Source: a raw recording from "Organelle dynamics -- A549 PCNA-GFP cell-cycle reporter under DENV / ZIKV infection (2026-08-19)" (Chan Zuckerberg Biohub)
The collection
Live A549 human lung adenocarcinoma cells, endogenously tagged with PCNA-GFP, were left uninfected (well B2) or infected at MOI 5 with Dengue (B3) or Zika virus (B4), 25 fields per condition, to record organelle and cell-cycle reporter dynamics under infection. Cells were seeded at 70,000 per well and imaged in 3D on the mantis label-free and light-sheet microscope.
This movie: one field of the Zika well. Left panel: PCNA fluorescence (white), a reporter of S-phase DNA replication foci. Right panel: label-free phase of the same field, one plane. 67 frames, 30 min apart, from 5 h to 38 h after infection; virus was added before filming. 0.227 µm per pixel. Fluorescence is a projection that may not span the whole cell depth, reduced in size, with gamma 0.55 and fixed contrast; the brightest parts can saturate. Bleaching, drift and focus are uncorrected. No channel shows which cells are infected. Fields of one well can overlap, so they are not independent replicates. The field was not chosen for its content and may be uneventful.

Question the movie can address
Over this period in the Zika-exposed well, how, if at all, do the PCNA signal (its pattern, brightness and location), cell division, and cell shape and number change?

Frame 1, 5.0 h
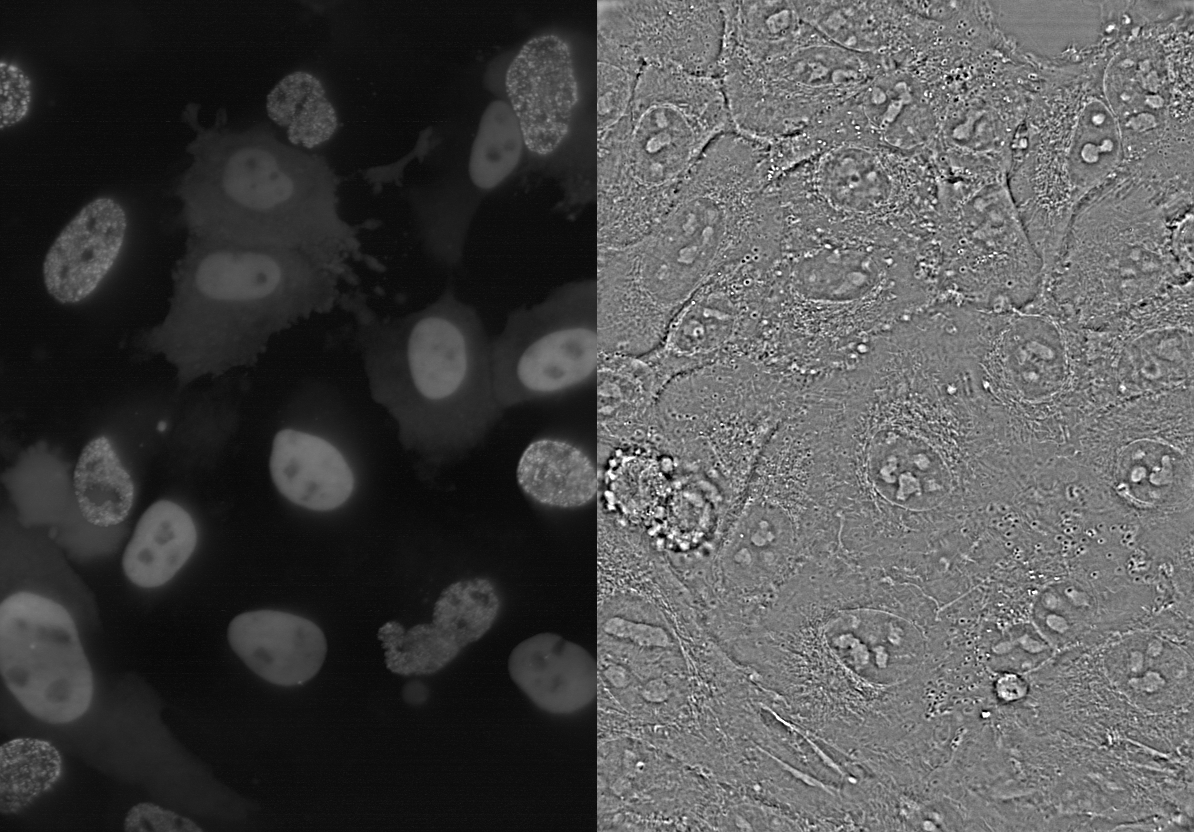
These A549 lung epithelial cells form a nearly confluent, asynchronously cycling layer, read out by endogenous PCNA. PCNA is the sliding clamp that holds DNA polymerases on the template. In G1 and G2 it is spread through the nucleoplasm, and in S phase it gathers at replication sites whose pattern shifts from many fine foci early to fewer, larger ones late.

Zika virus replicates its RNA on remodelled ER membranes in the cytoplasm, and in other cell types it can disturb DNA repair and mitosis [PMC9093132]. The movie can therefore test whether cells keep entering and finishing S phase, dividing and staying attached.

At 5 h, roughly half of the visible nuclei are replicating, with PCNA in dense speckles that leave the nucleoli dark. The others hold PCNA smoothly, so they are in G1 or G2, which one frame cannot separate. Several of these also have PCNA in the cytoplasm; the adjacent dim pair could be recent sisters in G1. One replicating nucleus is strongly lobed, an abnormality that needs no viral cause.

Phase shows mostly flat cells with distinct nucleoli. One rounded, granular cluster at the left edge has PCNA spread through adjoining cell bodies with no clear nucleus, so it is either a pair blebbing its way out of mitosis or dying cells. Nothing yet identifies infection, and without uninfected controls here, later changes cannot be pinned on Zika alone.

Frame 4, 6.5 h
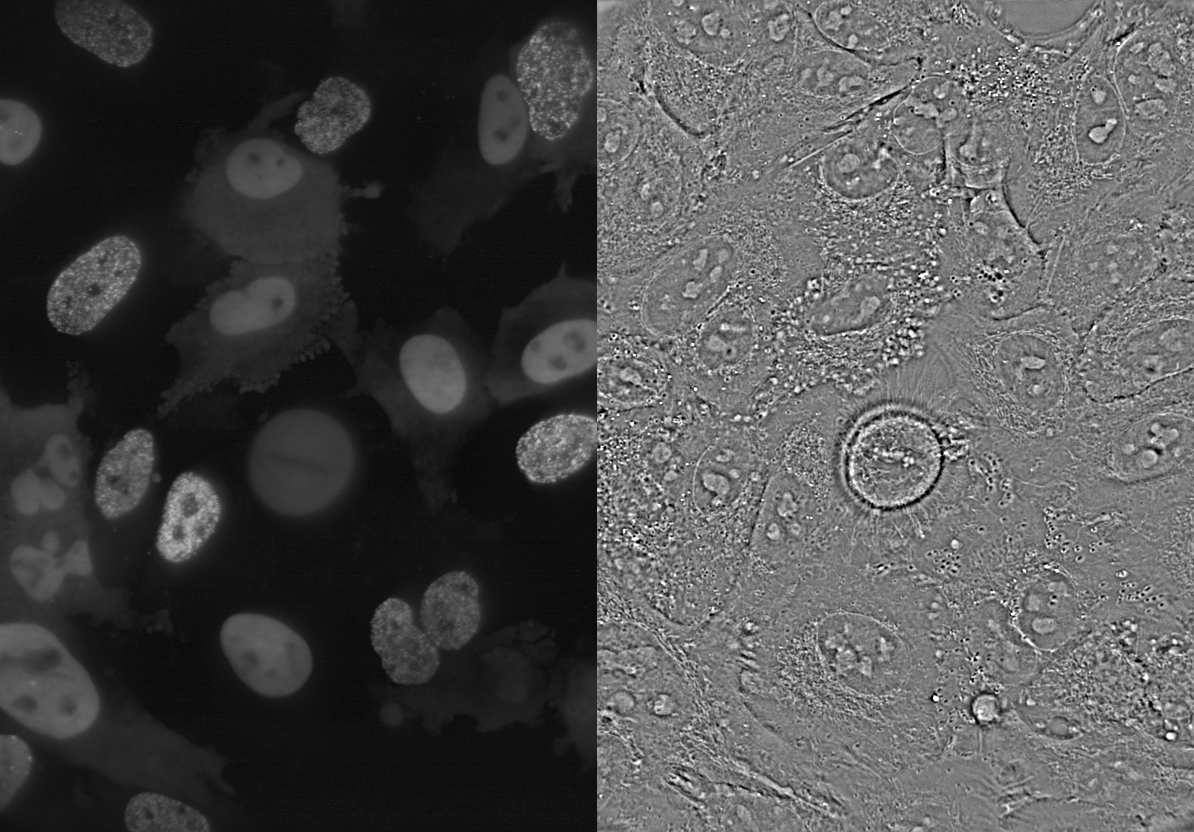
The layer is cycling actively at 6.5 h, with cells entering and leaving S phase and others dividing. One nucleus with smooth PCNA gained fine foci within 30 minutes and then brightened, so it was in G1 and has entered S phase as PCNA loads onto newly fired origins. Two nuclei at the left edge instead cleared their large late foci by 6–6.5 h, finishing replication.

The smooth central nucleus was in G2. It has rounded up on retraction fibres, and PCNA, freed by envelope breakdown, fills the cell except for a dark bar, the metaphase plate. A second smooth cell, at the right edge, was already at that stage at 6 h and has re-spread, suggesting quick mitotic exit.

The rounded granular cluster flattened into two cells with PCNA returning to lobed, fragmented nuclei, so it was almost certainly late mitosis. The lobes may be immature envelopes or missegregated chromosomes. PCNA still in their cytoplasm supports reading the similar upper pair as recent G1 sisters.

The lobed replicating nucleus now looks like two abutting nuclei, possibly one binucleate cell. Nothing here shows a block to replication or division.

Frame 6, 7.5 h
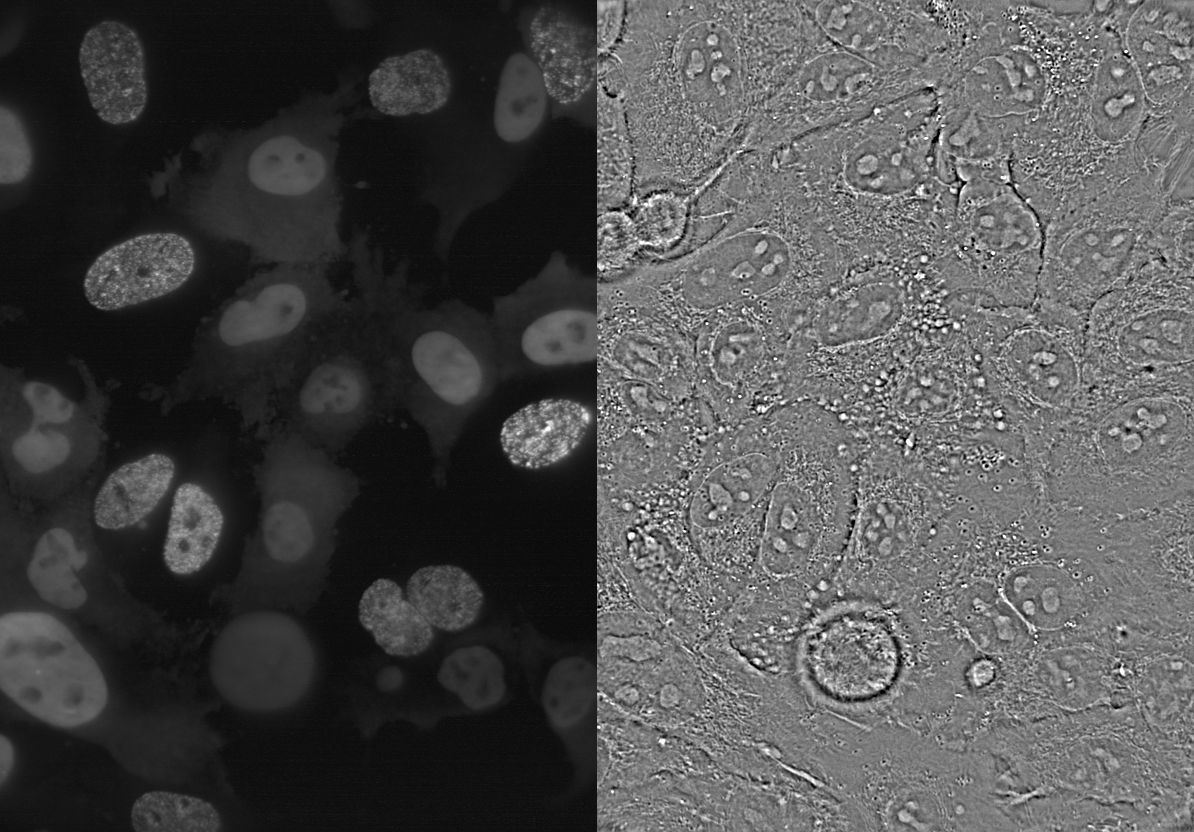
The layer is still dividing. The metaphase cell entered anaphase and split within 30 minutes, and by 7.5 h its flat daughters have rebuilt their envelopes and are re-importing PCNA, so their small, dim nuclei now stand out from the cytoplasm. The cell that was in metaphase at the right edge at 6 h also divided in two: its faint daughter nuclei, one beside the abutting replicating nuclei and one at the edge, had regained PCNA by 7 h. The smooth nucleus below the central metaphase cell proves to have been in G2: it lost its boundary and the cell rounded up, with no plate resolved yet.

S phase continues too, with one nucleus coarsening from fine foci to larger, brighter ones as replication moves to later domains.

The earlier late-mitotic pair keeps its bilobed and notched nuclei an hour on, making missegregation or lasting misshaping likelier than slow envelope repair.

Several flat cells show nuclei in phase but no PCNA, so fluorescence undercounts cells. A newly rounded pair at the left edge is similarly dark and could be dividing or dying.

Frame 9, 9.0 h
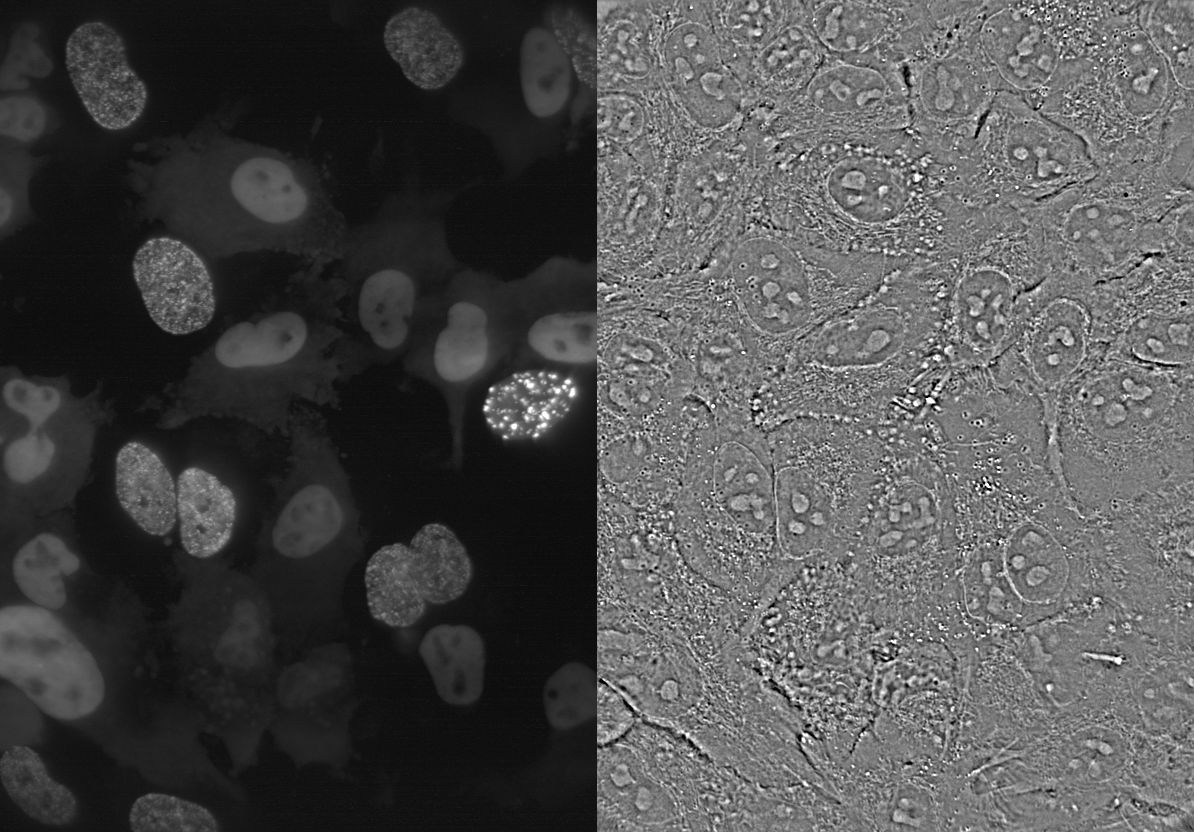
The rounded G2 cell has now left mitosis, but abnormally. By 8 h it had broken into three granular, blebbing lobes parted by deep clefts, which then flattened as three adjoining territories. At 9 h two of them hold faint, PCNA-dim nuclei, while the third shows only scattered PCNA specks. A tripolar division is therefore likely, with chromosomes shared unequally, although incomplete cleavage or heavy blebbing during a two-way split is not excluded. None of these needs Zika.

The earlier metaphase cell's daughters have moved apart. Their nuclei have enlarged and hold smooth PCNA, as import continues in early G1. The dark rounded pair re-spread rather than disintegrating, favouring division over death. At the left edge a nucleus that finished S phase at about 6 h has also divided: PCNA filled two rounded bodies at 8 h, and two small nuclei are re-importing it by 9 h, which puts its G2 at about 2 h.

S phase is progressing: the coarsening nucleus has resolved into fewer, intensely bright foci, consistent with replication reaching late, clustered heterochromatin. Several other nuclei remain finely speckled, including the abutting pair, which stays in step.

The bilobed nucleus persists, its lobes joined by a narrow neck, further supporting lasting misshaping.

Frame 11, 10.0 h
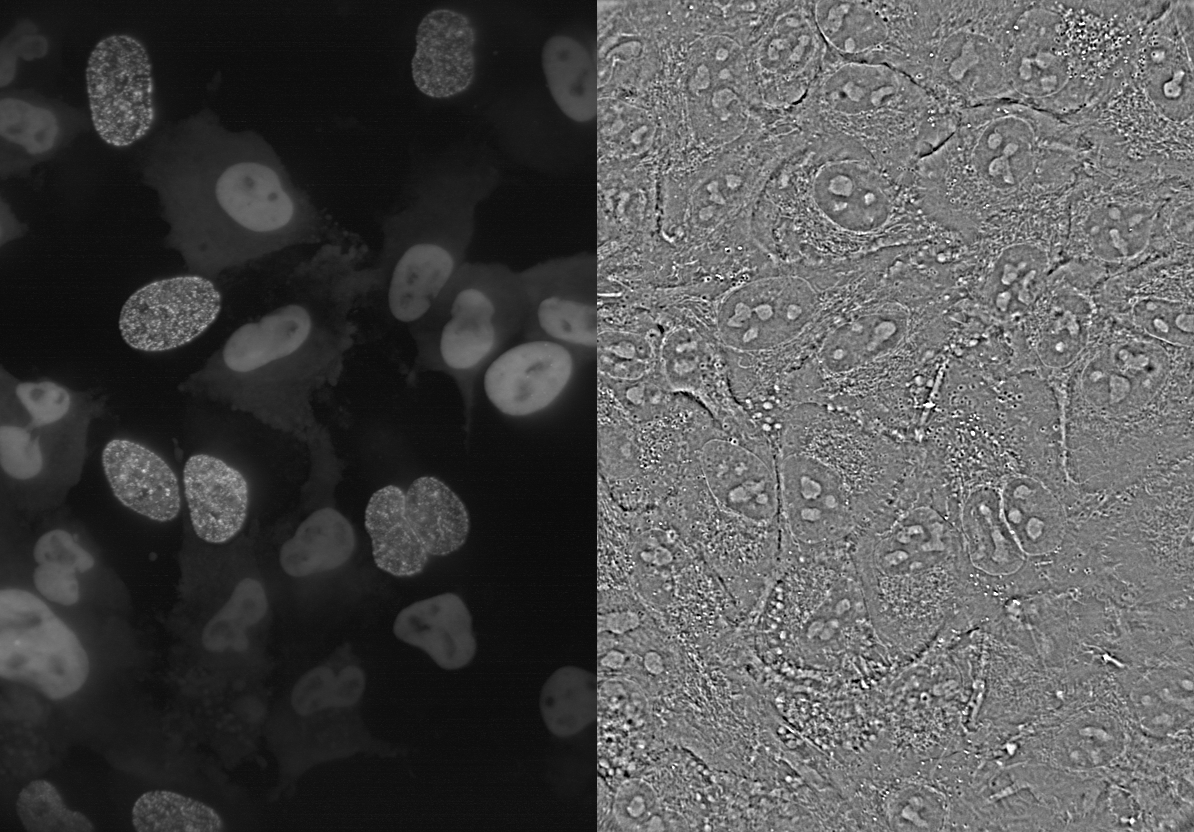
Replication has finished in one cell. Its nucleus, filled with bright late-S foci at 9 h, held only a few pinpoints by 9.5 h and is smooth at 10 h, so PCNA has been unloaded from DNA and returned to the nucleoplasm. That places the cell in G2 and confirms the late-S reading. This fast dispersal shows that at least this cell can complete S phase, although its infection status is unknown.

The other replicating nuclei are advancing more slowly. In the abutting pair, PCNA increasingly outlines the nuclear edges and short internal tracts, suggesting a shared move towards mid-S domains, while the left nucleus of the separate neighbouring pair gains a few larger foci.

Two daughters of the abnormal mitosis are re-importing PCNA into irregular nuclei. The third territory between them still holds only dim specks and one faint small body instead of a proper nucleus. It could be a third daughter that received few chromosomes in scattered pieces, or an anucleate lobe, so the tripolar reading stands but is unproven. No new mitosis or cell loss is evident at 10 h.

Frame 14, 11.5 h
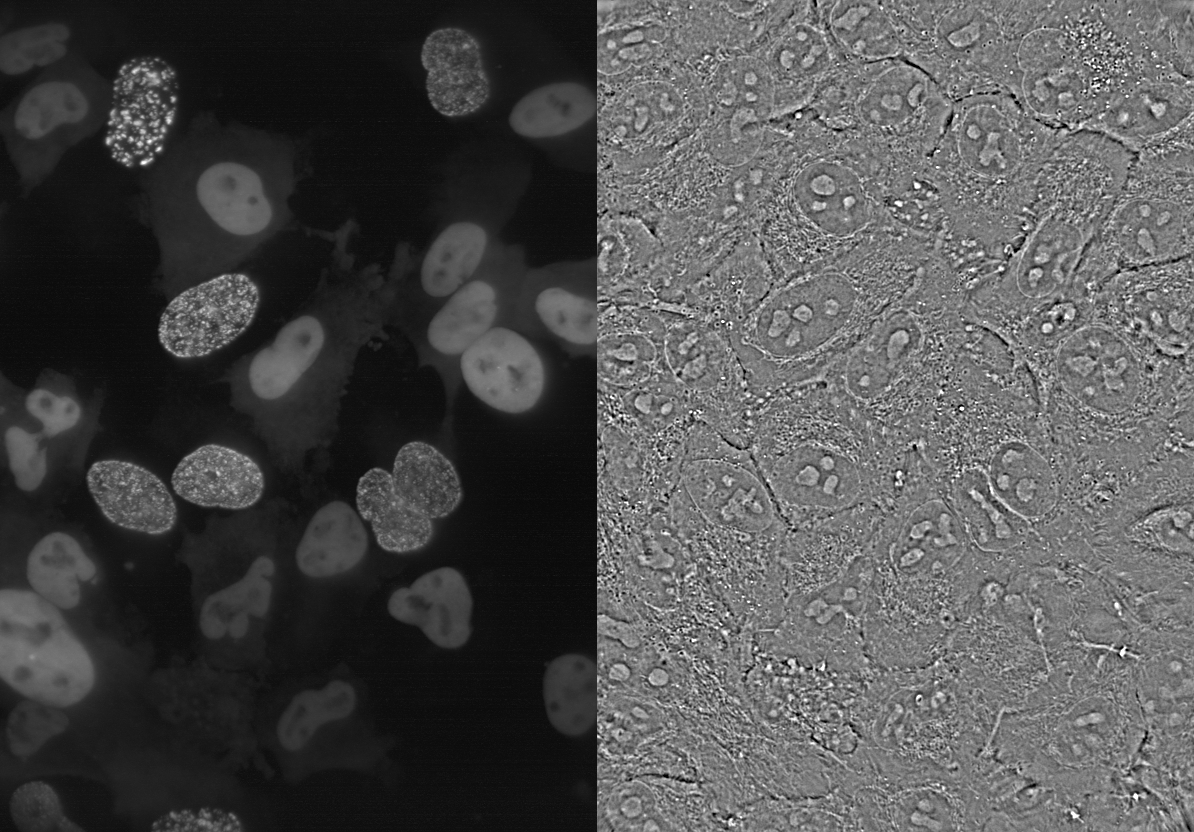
Replication is moving into later domains, and timing still differs between cells. The upper-left nucleus went from dense speckles at 10 h to fewer, large, intensely bright foci by 11.5 h. PCNA is probably concentrating where clustered, late-replicating heterochromatin is copied. A nucleus at the lower edge coarsens similarly, while the oval nucleus below the first changes more modestly. The abutting pair and its separate neighbours keep finer foci and bright rims, so they still look mid-S.

No smooth nucleus clearly enters S phase. Those in cells with cytoplasmic PCNA stay smooth, fitting G1, although an hour and a half is too short to suggest arrest. One folded nucleus in the right-hand group filled out into a smooth oval, showing that at least some nuclear deformation is reversible. The abnormal mitosis leaves two attached daughters with irregular nuclei, and the granular third territory beside them is also still attached.

No new division or clear death appears. These cells show no general replication block, but their infection status remains unknown.

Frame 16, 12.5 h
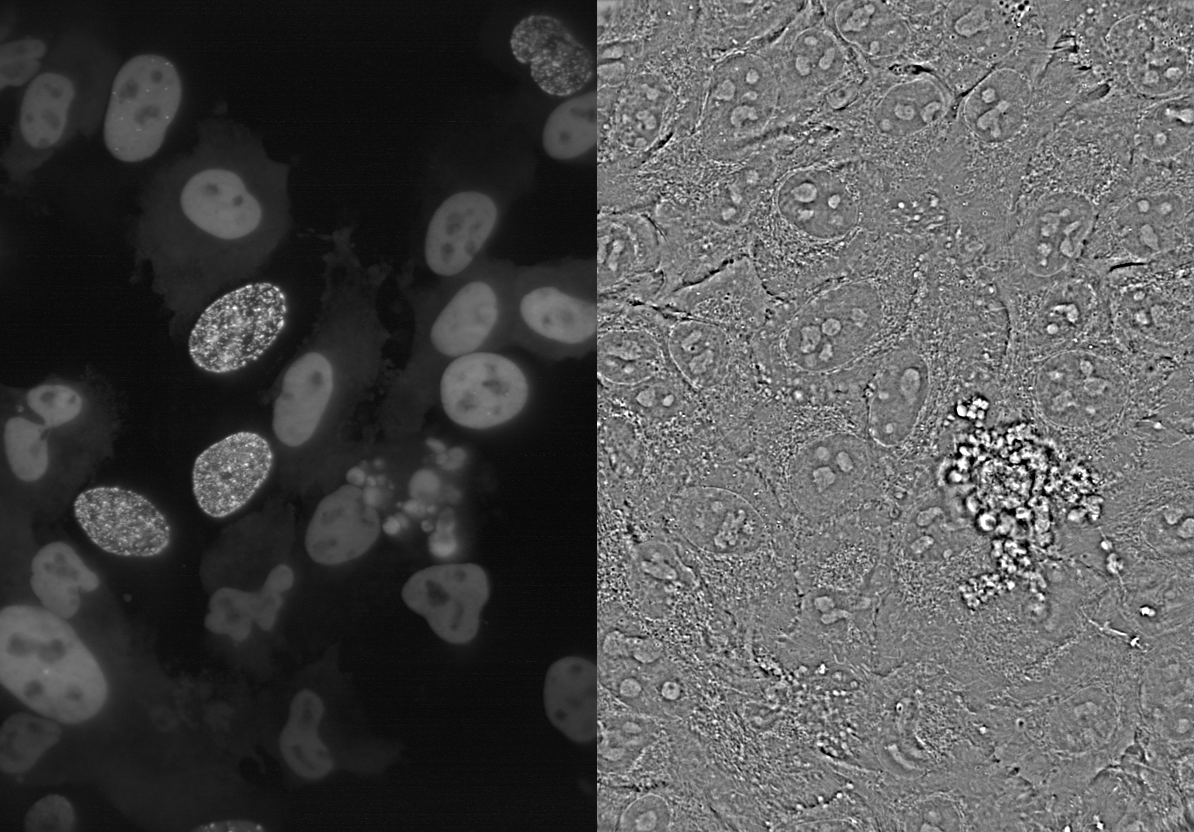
The abutting nuclei, still replicating at 11.5 h, have died together in the field's first clear death. By 12 h the cell was blebbing heavily while its nuclei had shrunk, separated and dimmed, with weaker foci but intact outlines. By 12.5 h the nuclei had disintegrated and PCNA filled clustered, rounded fragments. Blebbing before nuclear breakup, with PCNA held inside the fragments instead of leaking away, favours apoptosis over lysis. Their simultaneous collapse within one blebbing mass, after replicating in step, strengthens the binucleate reading. Replication stress, tetraploidy or Zika could be responsible; one death cannot separate them.

Neighbouring cells continue their cycle. The upper-left nucleus lost most of its large late-S foci by 12 h and is nearly smooth at 12.5 h, so it has essentially completed S phase and entered G2. The oval nucleus below and the separate pair have coarser, brighter foci, moving deeper into S phase. No new mitosis appears.

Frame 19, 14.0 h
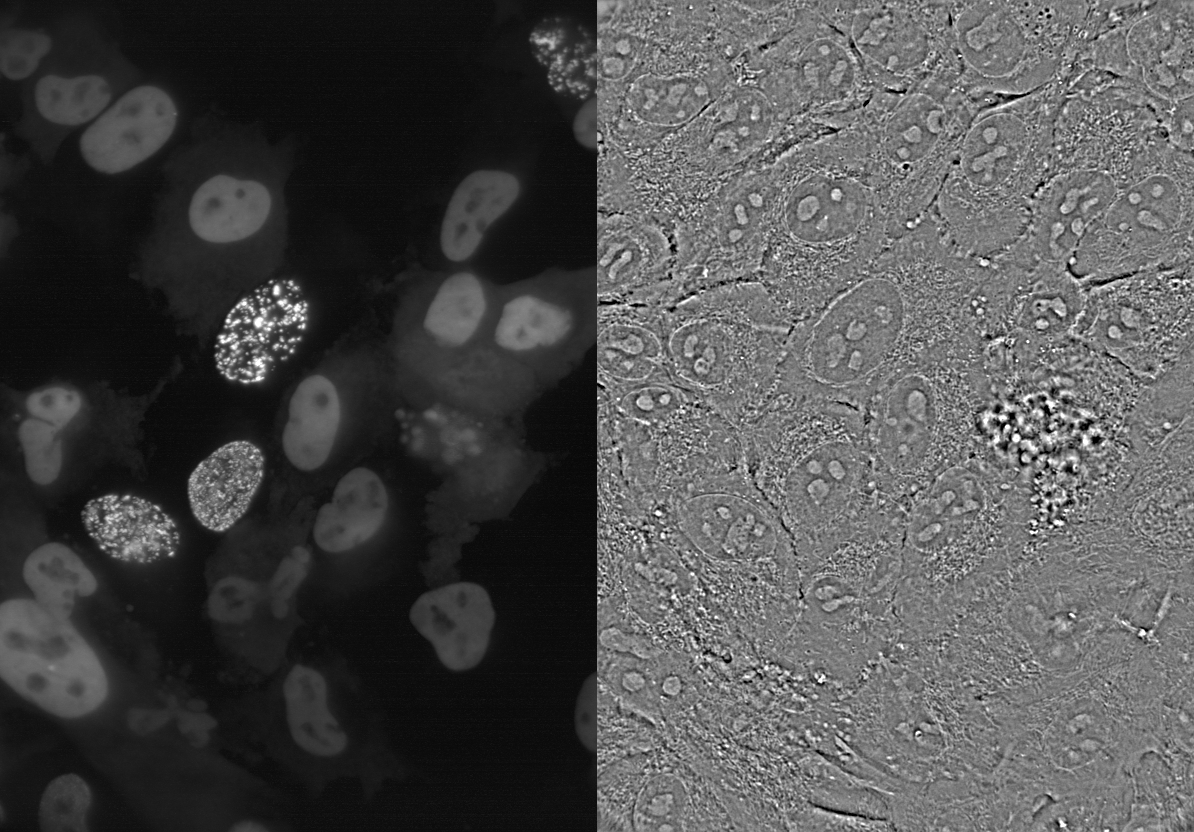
A G2 cell beside the apoptotic debris has divided quickly and apparently in two. Its nucleus had finished replicating at about 9.5 h and was nearly smooth at 12.5 h, so G2 lasted about 3.5 h. By 13 h PCNA had spread through a contracted cell with retraction corners, marking envelope breakdown. By 13.5 h two rounded daughters had separated, and by 14 h they had flattened, with PCNA still mostly cytoplasmic because nuclear re-import has barely begun. So mitosis, cleavage and re-spreading all still work here, even beside a dying cell.

The third product of the 8 h mitosis now declares itself as a cluster of small, PCNA-dim nuclear lobes in its own territory. That mitosis was therefore probably tripolar, leaving three daughters with misshapen or fragmented nuclei.

The dead cell's fragments have dimmed while neighbouring nuclei kept their PCNA, through degradation, leakage or a shift out of the imaged depth.

S phase continues at different rates. PCNA in the upper oval nucleus has gathered into large, separate late-S foci, and the nucleus at the upper-right edge has coarsened too. Of the separate pair, the left has moved ahead while the right stays finely speckled, so they are not in step. The upper-left nucleus has lost its last foci, supporting G2. No smooth nucleus clearly enters S phase.

